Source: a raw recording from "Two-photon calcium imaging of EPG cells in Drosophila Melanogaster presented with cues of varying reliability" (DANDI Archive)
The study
The authors image EPG neurons, the head-direction (compass) cells of the Drosophila central complex, in head-fixed flies walking on an air-supported ball, with a stripe and/or wind as direction cues. They ask how cue reliability shapes the head-direction signal and how cues are combined and learned.

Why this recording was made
It is one of many, from an initial block in which a bright stripe was the only cue, in closed loop (it moves with the fly's own turns), before stripe and wind were paired. Adult female, fly 32, 60D05/GCaMP7f; GCaMP7f brightens with calcium. The protocerebral bridge, a row of glomeruli in which each half maps all directions, runs across the frame. Top: fluorescence, mean of 12 planes. Bottom: the same view, rise above each pixel's 20th percentile in this clip; leftover brain movement also shows there. The clip covers 0 to 59.47 s in 183 frames, about 0.33 s apart, each averaging 3 volumes; fast changes and depth are lost. Rigid in-plane motion correction and smoothing were applied; contrast is fixed. Scale not recorded; the view is rotated 90 degrees and may be mirrored. Heading on the ball was recorded (about 855 degrees of net turning by 58.5 s) but is not shown; the excerpt had the most turning of three random ones.

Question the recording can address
Where along the bridge is calcium activity, and does its position or strength change as the fly turns?

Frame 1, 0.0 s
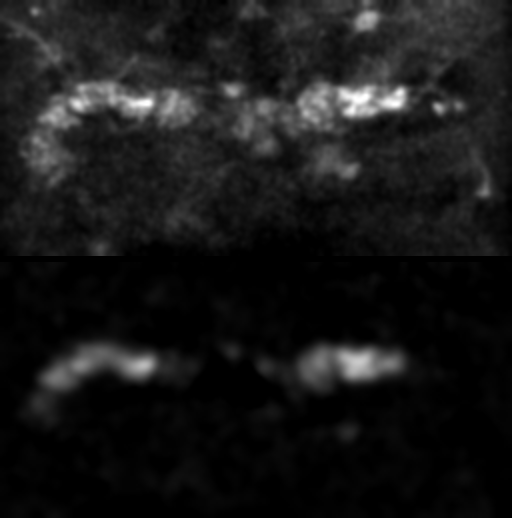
The EPG neurons hold the fly's sense of direction as a patch, or "bump", of calcium activity. From other work, each EPG cell receives input in one wedge of the ellipsoid body and sends its axon to one glomerulus of the protocerebral bridge (PMC5440168), so a single bump on the ring appears as two, one in each half of the bridge. Local excitation and broad inhibition sustain the bump, PEN neurons shift it as the fly turns, and ring neurons carrying visual input tie it to the stripe. With the stripe as the only cue, the test here is whether the paired activity travels along the bridge, and changes in strength, as the fly turns.

At the start, GCaMP7f reports raised calcium in both halves. In the half whose lateral end curves away, activity spans several glomeruli and is strongest toward the medial side of this stretch; in the other it forms a more compact group. The glomeruli around the midline are weak, with little rise above baseline, which fits one heading represented twice. The broader patch could be a wide bump, or one that moved during the averaged volumes. The far lateral end of the compact half is barely visible, either because the bump lies elsewhere or because of tilt or uneven labelling, so the two halves cannot be compared exactly. One frame does not give the heading.

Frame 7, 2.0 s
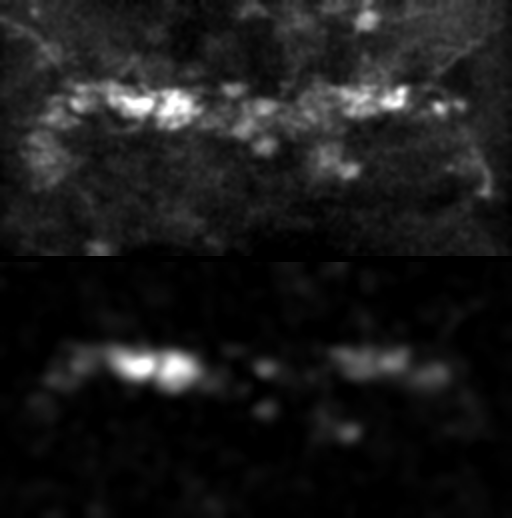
The EPG bump is moving along the bridge, as expected if the fly turned, and its two copies travel together. Until about 0.7 s the shift is slight and the other way: the curved lateral end of one half gains calcium, as does the medial side of the compact group. Activity then reverses. By 2.0 s it has left the curved end for two glomeruli nearer the midline, while the compact half's medial glomerulus fades and a more lateral one lights up. One copy approaches the midline as the other leaves it, which fits two maps laid out in the same order. The shift is roughly one to two glomeruli, probably driven by PEN input, with the moving stripe helping.

The bump also narrows and strengthens in the curved half, perhaps from faster turning or firmer visual drive. The other copy weakens, possibly because its lateral glomeruli are poorly sampled. The earlier broad patch lasted several frames, so movement within one average does not alone explain its width.

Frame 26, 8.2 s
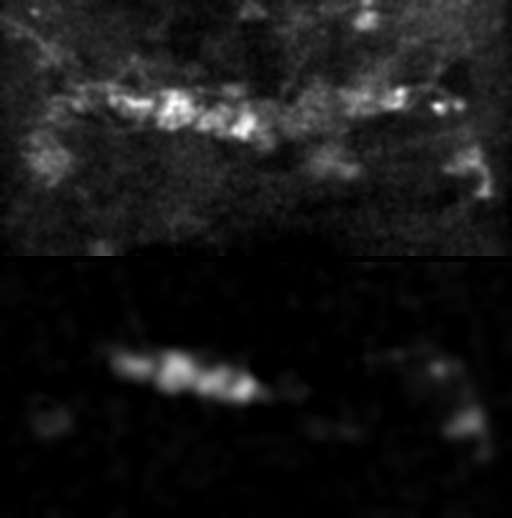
The EPG bump first wavers around one heading, then moves on in the direction it was already taking. By 2.9 s it slips back toward the curved lateral end, by 3.9 s it has moved toward the midline, and by 5.2 s it has partly returned, as if the fly made small turns both ways. From 6.2 s the shift is steadier: glomeruli next to the midline gain calcium while, in the other half, activity leaves the middle for the far lateral end. That end was therefore at least partly quiet earlier, not just poorly sampled.

At 8.2 s the tip of the curved end also rises faintly. Each half unrolls the ring, so its two ends represent neighbouring headings, and this may be the bump beginning to wrap around.

The bump is now weaker and spread over about four glomeruli in the curved half. Slow GCaMP decay behind a moving bump, or movement within the average, could explain this without weaker stripe drive.

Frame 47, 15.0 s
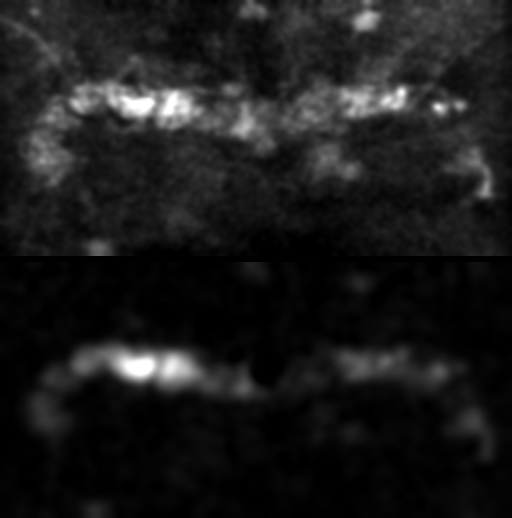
The EPG bump pauses near the seam of the map, then turns back. From 9.1 to 11.8 s it drifts only slightly onward and fades, holding the glomeruli beside the midline in the curved half and the far lateral end of the other. The tip of the curved end stays active, and the other half's midline edge rises faintly. This supports the bump's flank spilling across the join between neighbouring headings, but its peak never wraps.

By 12.4 s the bump strengthens in place, then by 15.0 s both copies retreat together, toward the curved end in one half and from the lateral tip to the middle glomeruli in the other. The ball record agrees: the fly held its heading within about 15 degrees from 9 to 12 s, then turned back about 100 degrees by 15 s. In other work, EPG bump strength varies with turning speed (PMC5440168), which would fit the dimming and recovery. However, a bright patch outside the bridge and the tissue below it dim and recover over the same seconds, so brain motion in depth probably exaggerates the change.

The bump stayed broad while almost still, so GCaMP decay behind a moving bump is not the main cause of its width. Faint activity along the rest of the bridge at 15.0 s may be fast movement, decay or brain motion.

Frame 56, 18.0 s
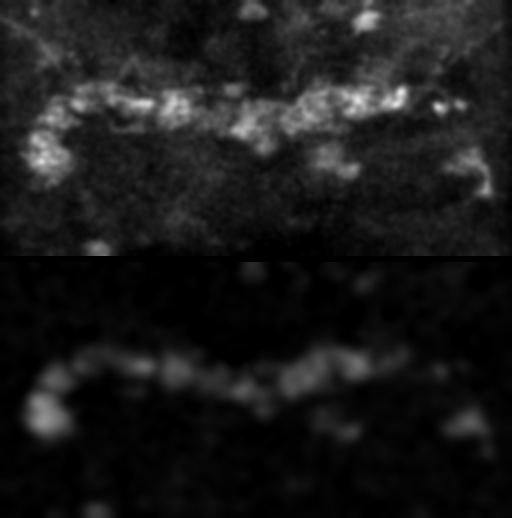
The EPG bump stops retreating, holds a heading for about a second, swings briefly further back, then gives way to weak, spread activity that favours a new heading. Through 16.0 s the same two central glomeruli of the curved half stay strong, with a slight shift toward the midline. By 16.7 s the more medial one has lost about half its rise while the arch brightens, and the other half's activity shifts medially, a paired step toward the curved end. By 18.0 s the curved tip is strongest there, while the medial glomeruli lead in the other half.

The route is unclear. The arch brightens modestly at 16.7 s but never carries the peak, whereas at 17.0 s the midline glomerulus and the tip are active together, as is the other half's far lateral end. That hints at wrapping across the seam. The ball record fits this direction: the fly turned about 80 degrees onward from 15 to 18 s. However, the new position lies roughly half the map away, more than the fly turned, so rotation alone does not explain it. Fading at one place and regrowth at another, which would shift the compass relative to the ball, may have contributed.

The bump is low although the fly kept turning at about 30 degrees per second, so a stop in turning is not the cause. Slower walking or weaker visual drive remain possible. Patches outside the bridge also brighten, so brain motion in depth may add to the diffuse signal.

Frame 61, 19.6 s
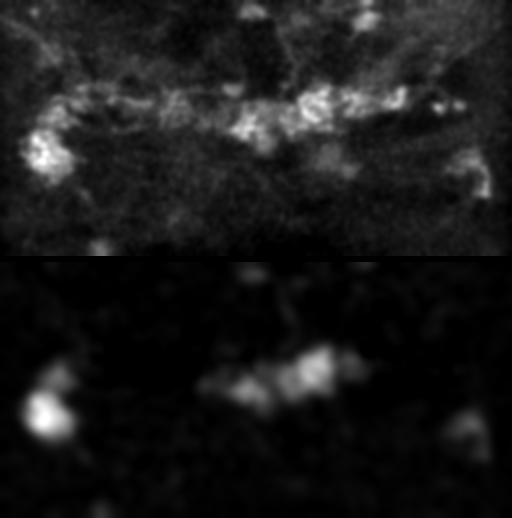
The EPG network settles on one heading: the weak, spread activity gives way to a strong bump straddling the map's seam. By 18.6 s most of the arch and the central glomeruli of the curved half have gone quiet, while the curved tip and the other half's medial glomeruli gain calcium until about 19.3 s. The peaks then stay in place. The ball record shows only a slow onward turn, about 36 degrees from 18.0 to 19.5 s, less than one glomerulus. Broad inhibition probably silences the losing glomeruli as local excitation builds the bump, perhaps with renewed stripe drive; GCaMP decay contributes to the fading. Brain motion alone would not easily produce these opposite changes in both halves.

The curved half's midline glomeruli and the other half's far lateral end remain weakly active, as expected if the bump's flank crosses the seam. Its peak now lies across the seam from where it paused at 9 to 12 s. This strengthens the case for wrapping at 17 s, though fading and regrowth remain possible. The fly's heading near 19.5 s is almost the one it held at 9 to 12 s, yet the bump sits about two glomeruli further on. The compass has therefore shifted relative to the ball, probably while activity was weak and spread.

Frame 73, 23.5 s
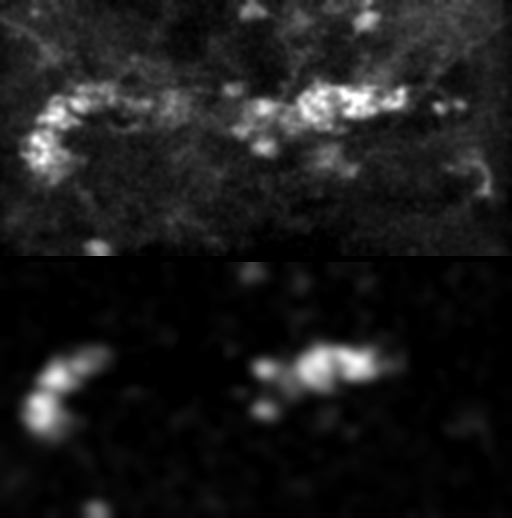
The EPG bump moves away from the seam in two small advances separated by a partial retreat, probably as the fly turned one way, drifted back, then turned again. By 21.6 s calcium spreads from the curved tip into the arch, while in the other half it rises in the glomerulus lateral to the peak. The far lateral end and midline glomeruli fade, as expected when the bump's flank no longer crosses the seam. By 22.2 s much of this reverses, then by 23.5 s the advance resumes.

This is the order in which the bump moved toward the seam from 2 to 8 s, so it fits onward rotation after a wrap, though it does not settle the route at 17 s. The old peaks stay active as their neighbours join, so the bump broadens more than it jumps; GCaMP decay may contribute.

Two small spots near the midline brighten at 23.5 s against the fading around them. They may be part of a medial glomerulus, but a patch outside the bridge also brightens, so brain motion in depth is possible.

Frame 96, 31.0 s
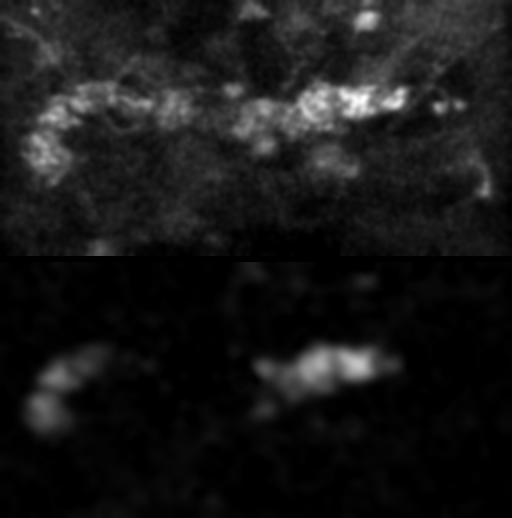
The EPG bump swings back and forth around one heading while weakening, probably as the fly made small turns both ways and walked more slowly. At 24.8 s calcium reaches through the arch toward the midline in the curved half and shifts laterally in the other; by 26.1 s both copies retreat. A weaker advance follows at 27.4 s and another retreat by 28.4 s. At 29.7 s faint activity extends along the curved half, then by 31.0 s the bump is compact again.

The bump persists as it dims, which fits recurrent excitation and stripe input holding a heading with less drive. The curved half fades more than the other, so a purely shared change is not enough; unequal sampling or brain motion in depth may contribute.

The two spots near the midline tend to dim during advances and brighten again with the retreat at 28.4 s. This favours heading-tuned medial EPG terminals, though the patch outside the bridge recovers slightly then too, so depth motion remains possible.

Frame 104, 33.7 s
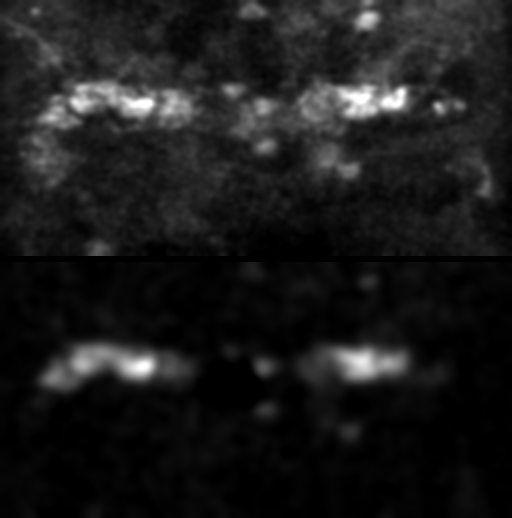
The EPG bump regains strength and, after one more swing back, moves on in its earlier onward direction, probably because the fly turned faster. By 32.0 s calcium reaches through the arch in the curved half and concentrates more laterally in the other. Both copies retreat by 32.7 s, then advance again. By 33.7 s the curved tip is nearly quiet and the arch's medial end is strongest, while the other half has lost most of its medial activity. The whole bump shifts by one to two glomeruli in a second, probably PEN-driven with the stripe helping.

Both copies brighten, which fits more turning-related drive or firmer visual input. From 32.0 s the curved half's glomeruli nearest the midline sit at or below baseline, as expected if a stronger bump recruits broad inhibition.

The two midline spots lose about 40 per cent of their rise between 33.3 and 33.7 s, as the compact half's medial glomeruli lose half or more of theirs. They fade with the bump's departure, only less completely, which still fits heading-tuned EPG processes.

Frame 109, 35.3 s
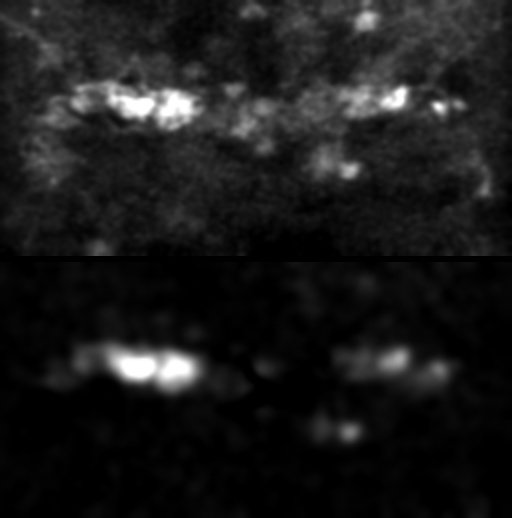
The EPG bump wavers for about a second, then steps onward again, probably as the fly paused or made small opposing turns before turning once more. After 34.6 s the curved half's arch loses calcium while the more medial of the two central glomeruli brightens about fourfold and joins its already bright neighbour. In the other half, medial activity fades, the peak moves laterally and the stretch beyond the middle glomeruli rises by 35.3 s; the far lateral end stays quiet. This paired shift of about one glomerulus fits PEN-driven rotation with stripe support.

Those two central glomeruli also dominated at 16.0 s. If the bump did wrap at 17 s, it has now made roughly one lap; the return fits a stable map but does not prove the route.

The curved half strengthens as the other weakens, so a shared rise in drive is not enough. A similar imbalance accompanied the lateral shift at 2.0 s, supporting poorer sampling or labelling of that lateral stretch.

The midline spots dim, while the nearer of two spots lying in the lateral stretch brightens strongly as the bump arrives. Such opposite changes fit heading-tuned EPG processes better than depth motion.

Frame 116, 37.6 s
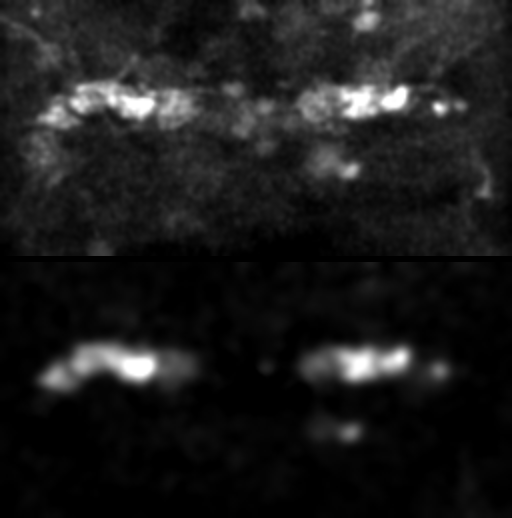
The EPG bump holds one heading for about 1.6 s, with a small wobble, then swings back against its onward direction, probably because the fly paused and then turned briefly the other way. At 35.9 s calcium leans slightly toward the curved lateral end in one half and medially in the other, but by 36.9 s both copies have returned. Within the next 0.7 s the more medial of the two central glomeruli fades in the curved half while the whole arch brightens, including its lateral part; the tip beyond stays quiet. In the other half, activity drops in the stretch beyond the middle glomeruli and rises medially. This paired shift of about one glomerulus fits PEN input for the opposite turn, with stripe support.

The rise ahead of the moving bump is new activity, though slow GCaMP decay may help keep the old peak bright. As the compact half's copy moves medially it strengthens, reversing the imbalance at 35.3 s and further supporting poorer sampling or labelling of the lateral stretch.

The nearer spot in that stretch brightens by 36.9 s and dims again with the swing back, as a heading-tuned process would.

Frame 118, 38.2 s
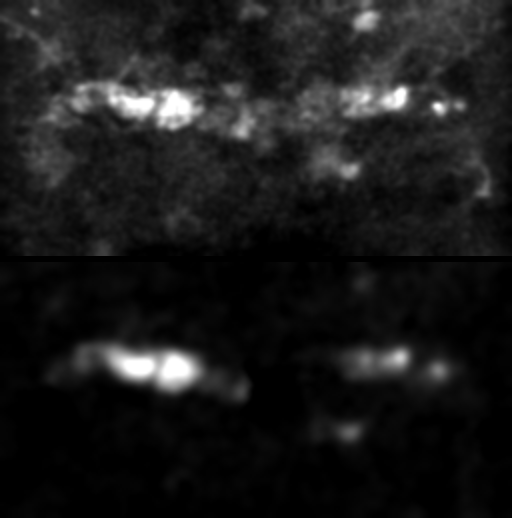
The EPG bump reverses again and moves onward, so the swing back at 37.6 s was brief, probably a short counter-turn followed by a faster turn in the usual direction. Over 0.6 s the arch of the curved half loses calcium, its lateral part first, while the more medial of the two central glomeruli rises from dim to as bright as its neighbour, and faint activity reaches toward the midline. In the other half the medial glomeruli fade first and the middle one follows, leaving the peak more lateral. This paired shift of roughly one glomerulus fits PEN drive with stripe support. The quick loss at the trailing edge shows that GCaMP decay is not holding the old position for long here.

The curved half strengthens as the other weakens, and the far lateral end barely gains. This is the same imbalance as at 2.0 and 35.3 s, so poor sampling or labelling of the stretch beyond the middle glomeruli remains the likeliest reason.

The nearer spot in that stretch hardly changes over this step. A cell tuned to a heading between the two positions would do the same, so this does not argue against heading tuning.

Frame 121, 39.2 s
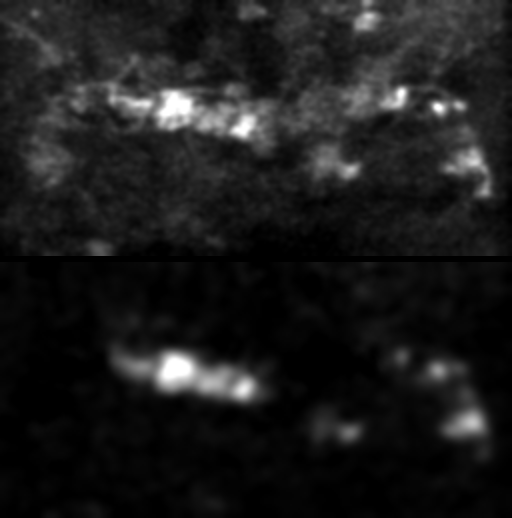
The EPG bump keeps moving onward toward the seam as the fly continues its turn; the ball record shows about 110 degrees from 37.5 to 39.0 s, among the fastest turning in the clip. Much of the bump's shift comes in the last 0.3 s. In the curved half the remaining arch activity fades by 38.9 s, then the more lateral of the two central glomeruli dims sharply while those beside the midline brighten. The more medial central glomerulus remains the peak. In the other half, the middle glomeruli fade as the far lateral end, faint at 38.9 s, lights up by 39.2 s. This paired shift of one to two glomeruli fits continued PEN drive with stripe support. The curved tip shows no clear rise, so nothing yet shows the flank crossing the seam.

The strong signal at the far lateral end confirms that poor sampling or labelling affects the stretch between it and the middle glomeruli, rather than all lateral glomeruli. In that stretch the nearer spot stays bright while the farther one brightens together with the far lateral end. Activity thus passes along the spots in the same order as along the bridge, which supports heading-tuned EPG processes there.

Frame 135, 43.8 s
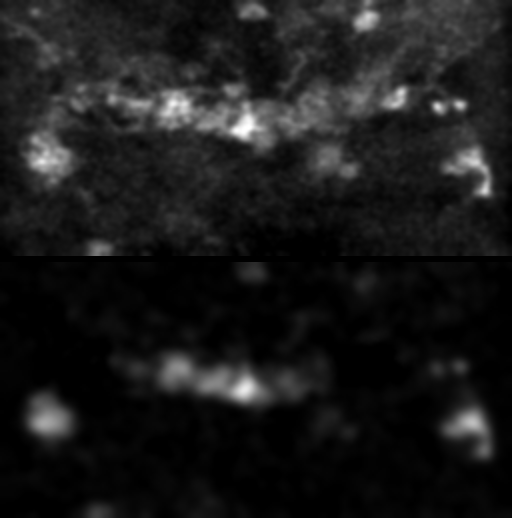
The EPG bump swings back, then carries its activity across the map's seam, probably because the fly made a short counter-turn before resuming its usual direction. Through 41.5 s the more lateral central glomerulus of the curved half brightens as those beside the midline dim, and the other half's far lateral end fades. From 42.2 s this reverses: by 43.1 s the midline glomerulus, curved tip and far lateral end are all bright, and by 43.8 s the central glomeruli have faded while the other half's medial edge rises weakly.

The tip lights up while the arch stays quiet, as expected when the bump passes between neighbouring headings mapped to opposite ends of each half. This makes a wrap at 17 s more plausible. The peak has not clearly crossed yet, since the midline glomerulus and far lateral end remain strong.

Patches outside the bridge brighten slightly, so brain motion in depth may contribute, but it would not easily explain these opposite, paired changes.

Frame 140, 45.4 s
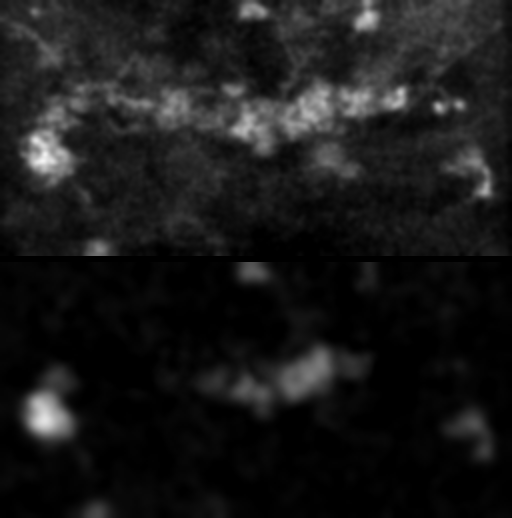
The EPG bump's peak now crosses the map's seam, probably because the fly kept turning slowly in its usual direction. The clearest step comes by 44.1 s, when the compact half's medial glomeruli brighten as the curved half's central glomerulus fades. After that the handoff is gradual: the midline glomerulus and far lateral end dim while the curved tip strengthens, and by 45.4 s faint activity enters the arch and the next glomerulus of the compact half. Overlap on both sides of the seam for over a second fits a broad bump, with GCaMP decay adding to the fading side.

Here the crossing is continuous, with opposite ends of each half exchanging activity while the rest stays quiet, as expected if the two ends join on the ring. Wrapping at 17 s is therefore the likelier reading. PEN input probably drives the shift, with stripe support.

The two spots beside the compact half lose most of their rise along with the far lateral end, which fits heading tuning. A patch outside the bridge brightens, as it did when the bump lay across the seam at 19.6 s, so it may be heading-tuned too, although some depth motion remains possible.

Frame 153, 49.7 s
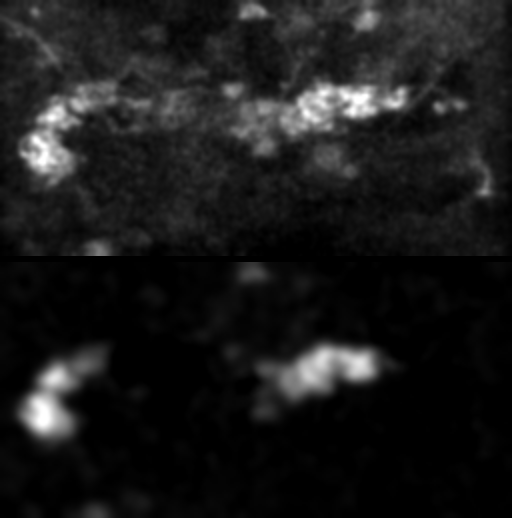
The EPG bump lingers at the seam, weakens as it slips back, then strengthens sharply as it moves onward. The ball record shows no net turning between its samples at 46.5 and 48 s, then almost 90 degrees onward by 49.5 s, so the fly paused or made small opposing turns before turning faster. Until 46.7 s the bump edges forward, as the far lateral end fades. By 47.7 s the arch and the compact half's more lateral active glomerulus dim, while the curved half's midline and central glomeruli brighten. This reverses by 49.0 s. By 49.7 s calcium fills the curved tip and arch and two glomeruli of the compact half, while the midline glomerulus and far lateral end go nearly quiet.

A bright patch outside the bridge and the tissue below it also dim by 48 s, so depth motion may deepen the weakening. That patch stays dim as both copies brighten, so a shared rise in drive explains the recovery better. PEN input during faster turning probably contributes, perhaps with firmer stripe drive. The stronger bump may also recruit inhibition that clears the seam, as suggested at 33.7 s, although rotation alone would remove some of that flank.

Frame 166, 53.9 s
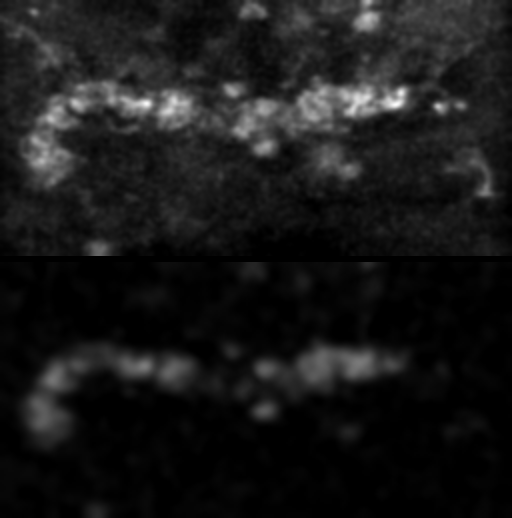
The EPG bump holds its heading with a small wobble, advances away from the seam, then breaks into weak, spread activity. By 50.3 s both copies lean onward, but by 51.0 s they slip back, leaving the curved tip and the compact half's more medial glomeruli strongest through 51.6 s. By 53.3 s calcium has moved through the arch to its medial end as the tip fades, and the other copy has moved laterally, probably under PEN drive as the fly turned onward.

The ball record shows about 110 degrees of onward turning from 49.5 to 54.0 s, while the bump moved little more than one glomerulus. The compass is therefore falling behind the fly. At 53.9 s the arch and tip dim while the more medial central glomerulus rises, so decay alone cannot explain the spread. The fly was turning at only about 30 degrees per second, slower than during compact shifts such as the one at 38 to 39 s, so a fast turn is an unlikely cause. A bump losing drive, as at 18.0 s, or competing positions are likelier. The compact half mainly dims, perhaps because its copy is entering the poorly sampled stretch.

The midline spots are bright again while the bump occupies the arch, as at 23.5 s, which fits heading tuning. Patches outside the bridge change in different directions, so depth motion may contribute.

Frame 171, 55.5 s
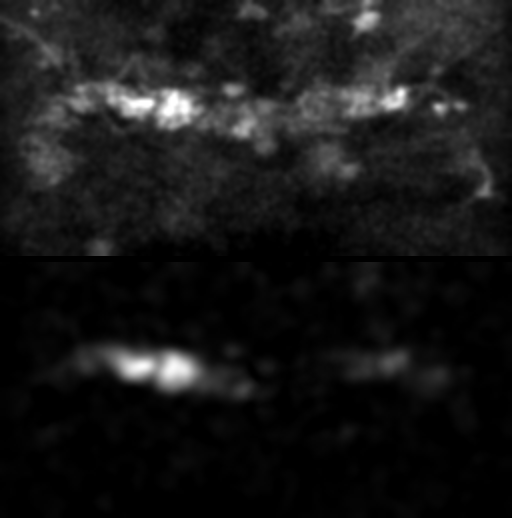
The EPG network resolves its weak, spread activity into one strong bump about two glomeruli further onward. In the curved half the two central glomeruli brighten, trading the lead between 54.6 and 55.2 s, while the tip and arch fade gradually and then more sharply by 55.5 s. The other copy leaves its medial glomeruli, and faint activity appears in the poorly sampled stretch, again explaining its weakness. Recurrent excitation and broad inhibition probably sharpen the bump.

The ball record shows the fly turning back by about 35 degrees between 54.0 and 55.5 s, opposite to the bump. The jump is therefore not simply driven by turning. It makes up the lag of the previous seconds and returns the bump to central glomeruli it had used for similar headings at 2 to 7 s and near 35 s, so the stripe may have re-anchored the compass, although its position is not shown. The tip stayed active for over a second, longer than the trailing edge at 38.2 s, which also fits temporarily weak competition among headings. The midline spots fade with the bump's departure, and some patches outside the bridge fade too, so depth motion may contribute.

If the 17 s wrap is real, the bump has returned here after about two laps since 16 s. The fly turned about 725 degrees over the same time, which is also two laps.

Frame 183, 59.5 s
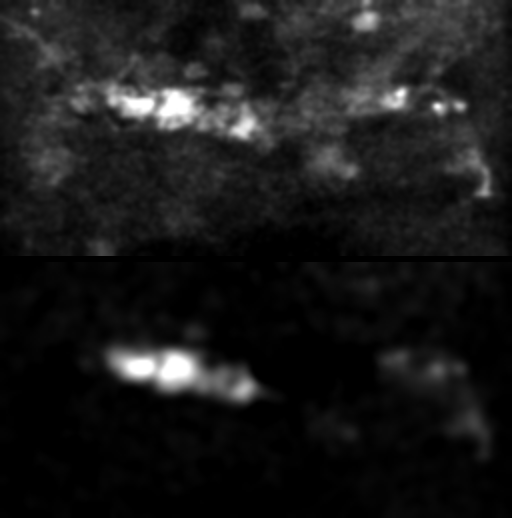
The EPG bump stays strong while rocking around one heading, ending slightly further onward, probably as the fly made small turns both ways. Both copies slip back by 56.2 s, advance by 56.9 s and retreat by 57.5 s. They then advance through 58.8 s, when the curved half's midline glomeruli and the other half's far lateral end are strongest. By 59.5 s these have dimmed and the more lateral central glomerulus recovers. Opposing PEN inputs could drive these swings, with the stripe helping to anchor them. The ball record shows only about 45 degrees of net onward turning from 55.5 to 58.5 s and is too coarse to resolve the swings. The curved tip stays quiet, so the bump does not cross the seam again.

The nearer spot beside the compact half is brightest around 58 s and dims as the bump passes on toward the far lateral end, as expected of an EPG process tuned to intermediate headings.

Across the clip, paired activity moves along both halves and, by the onward route at 17 s, travels about 860 degrees while the fly turns 855. The match is not rigid: near-identical bump positions across the seam at 19.6 and 49.0 s belong to headings about 170 degrees apart. Bump strength varies too, even at nearly constant headings, without a clear relation to turning rate.

